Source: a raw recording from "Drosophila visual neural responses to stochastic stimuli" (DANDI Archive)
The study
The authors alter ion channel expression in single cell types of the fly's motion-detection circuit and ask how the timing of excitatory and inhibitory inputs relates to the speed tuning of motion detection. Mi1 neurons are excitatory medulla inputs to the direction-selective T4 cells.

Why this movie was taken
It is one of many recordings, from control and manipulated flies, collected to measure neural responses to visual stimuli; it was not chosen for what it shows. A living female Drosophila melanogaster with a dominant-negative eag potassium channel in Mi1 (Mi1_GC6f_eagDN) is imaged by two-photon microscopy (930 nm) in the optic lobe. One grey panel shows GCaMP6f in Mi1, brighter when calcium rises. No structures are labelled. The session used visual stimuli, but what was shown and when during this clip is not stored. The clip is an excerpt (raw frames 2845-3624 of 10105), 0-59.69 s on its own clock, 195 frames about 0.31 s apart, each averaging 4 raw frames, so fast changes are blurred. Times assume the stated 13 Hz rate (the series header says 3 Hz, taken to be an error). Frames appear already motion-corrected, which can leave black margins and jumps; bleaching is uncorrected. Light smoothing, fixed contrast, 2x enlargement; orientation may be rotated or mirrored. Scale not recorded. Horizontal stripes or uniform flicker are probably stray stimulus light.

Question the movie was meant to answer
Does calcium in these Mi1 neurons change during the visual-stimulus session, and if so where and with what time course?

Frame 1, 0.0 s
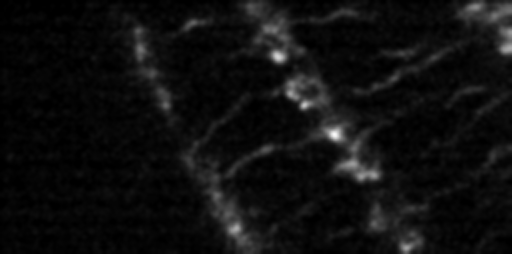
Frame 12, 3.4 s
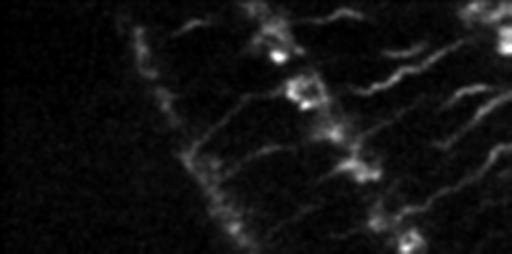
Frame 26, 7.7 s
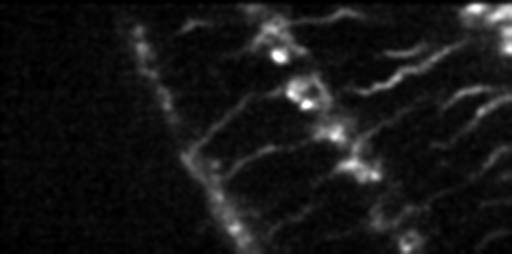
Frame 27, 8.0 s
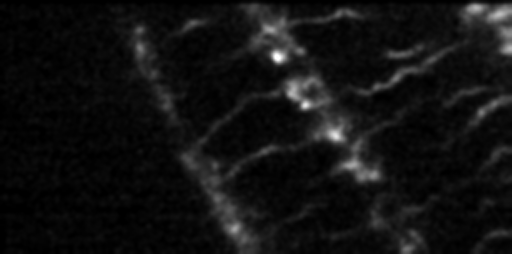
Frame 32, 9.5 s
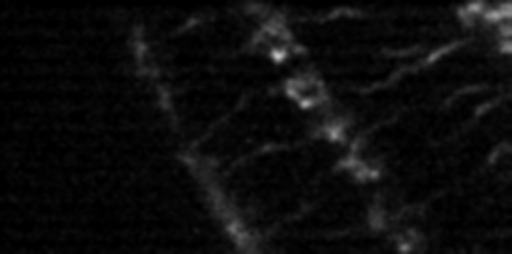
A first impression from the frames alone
One cluster may hold two overlapping Mi1 arbors with opposite relations to the light. Frames: this cluster is compact and bright late in several steady epochs (22.2, 32.3 and 42.5 s), when its process toward the outer stratum can be clear (strongly at 22.2 s), and it has a broad, diffuse surround in flicker (13.5-15.1, 33.2, 44.3-46.5 and 54.5 s). The notes call each spread or tightening movement, but many fall at or near switches: spreading by 12.6, 33.2 and 43.4 s, tightening at 38.2 and 48.0 s. Inference: the surround may be one cell driven by flicker and the compact varicosity another that is lower then, so that calcium changes look like a change of shape. Limits: at 25.5 s the cluster is compact during flicker, it spreads slightly before the 12.9 s switch, and stimulus-locked depth movement would look similar.

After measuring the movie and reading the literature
Two nerve cells probably blended in one spot
One bright cluster in this fly brain seems to widen when the stimulus light flickers because the fluorescence around its centre rises, probably from another cell's branches, while the centre shows no consistent change.

A compact spot between a ring-like and a forked arbor seems to spread when the stimulus flickers and tighten in steady light. The first reader proposed two superimposed Mi1 cells with opposite responses. The shape change is real, two sources are probable, and opposite responses are not supported.

Limits first. There is no structural marker or sparse labelling. NMF did not split the cluster. In the one other clip tested, from the same fly, a spot at a similar place brightens in 7 of 7 flicker epochs with its halo, and its core/halo ratio goes the other way. That view differs (image correlation 0.71), so it may not be the same cell. Everything positive concerns one cluster in one clip.

The stimulus state was read from stray light in the background. The core/surround ratio averages 3.31 in flicker and 4.09 in steady light and is lower in 6 of 6 flicker epochs. The named frames mostly agree; 25.5 s does not, and at 12.6 s the ratio has dropped before the switch. The surround supplies the change (+21 to +27%). The core is unchanged, up in 3 epochs and down in 3. The process to the left stratum is not conspicuously bright at 22.2 s, contrary to the reader (1.02 of its mean).

After removing shift terms and the average stimulus response, the core follows that process better than the surround does (0.71 against 0.48), in 6 of 6 cycles. The surround follows the ring better (0.63 against 0.43), in 5 of 6. The difference exceeds a circular-shift null (p 0.006) and is present in flicker and steady light separately; five placebo spots show smaller gaps. This makes two processes likely. Which cell owns the surround is open, since shared stimulus drive also produces correlation.

Focus movement is made less likely by five other spots, whose contrast changes are small and of either sign, but a weak common factor (rho up to -0.41) leaves local movement possible.

Could data handling have produced it? Averaging four raw frames hides fast responses and could make a transient rise and fall look flat in the core. A single optical section with limited depth resolution, plus smoothing, is exactly what would blend two cells. The prior motion correction could leave residual jitter, which was regressed out. The one-minute excerpt gives only six epochs. Stray light is too small (3.8 units against about 150).

Mixing of overlapping cells is known (PMC10515957), and Mi1 arbors have been imaged with separate regions per cell under stochastic light (PMC6823504). The source paper could not be opened. What remains is one instance: a region drawn around this cluster would average a driven and an apparently undriven signal.

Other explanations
1. Opposite relation to the light, about 0.05. For: core minus twice the surround is -28% in flicker, lower in 6 of 6 epochs, but the factor is arbitrary and p is 0.12. Against: raw core up in 3 and down in 3 of 6 epochs; its process, measured off the overlap, +4%, up in 3 and down in 3 of 6; the similar spot in the second clip rises in 7 of 7.

2. Stimulus-locked depth or focus movement, about 0.1. For: single plane, no structural channel. Against: contrast of 5 other spots changes little and with either sign (t +2.7, +0.5, -1.3, -2.3, +1.9; core -7.2); global sharpness does not fall in flicker (0.256 on, 0.251 off). Against this defence: topdot contrast is related to core contrast (rho -0.41), as are ringDot (-0.25) and sharpness (-0.22), so some common factor remains; a local movement is not excluded.

3. In-plane jitter, about 0.03. For: ratio against dy, rho -0.36. Against: mean shifts differ by about 0.1 px between states; dissociation survives shift regression.

4. One cell with unequal compartments, about 0.1. For: shared signal r 0.63. Against: each compartment has a different distant partner. Not excluded.

5. Stray stimulus light, below 0.02. Background mean 88.8 on, 85.0 off, subtracted per frame; surround rises about 150 units.

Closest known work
Nearest opened: PMC6823504 (passages opened): two-photon imaging of Mi1 arbors at about 13 Hz under a stochastic binary full-field stimulus, with ROIs outlined as different cells, using voltage and glutamate indicators. Same cell type, frame rate and kind of preparation; the passages read do not describe overlap or apparent shape change, and the indicator differs.

PMC10515957 (maskNMF preprint, passages opened): states that overlapping cells mix signals in a pixel and need demixing. Same kind of phenomenon; not Mi1.

PMC13211874 (passages opened): GCaMP6f in Mi1, light-onset transient and plateau, hand-drawn ROIs on mean intensity; the passages read report no within-ROI mixing.

PMC8371135 (passages opened): only a circuit scheme with Mi1.

PMC5871355 (CNMF-E; search abstract only, not opened): demixing under high spatial overlap.

Left as new: only the instance, one Mi1 cluster whose apparent shape follows the stimulus state.

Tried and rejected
Two-component NMF: failed to separate the footprints; counts against a clean split. Subtracting 0.5-2 times the surround from the core: sign depends on an arbitrary factor, none significant. Generic search for dissociated neighbouring spots in six movies: nearly every pair beat the time-shifted null, so uninformative. Lower-right arbor as a suppressed cell: -10%, signs differ between epochs. Ring as sole owner of the surround: right-hand process remains related given the ring (0.62) and leads in frame differences (0.78 against 0.45); shared stimulus is an alternative. First registration call failed and was rerun. Raw 13 Hz frames are not available.

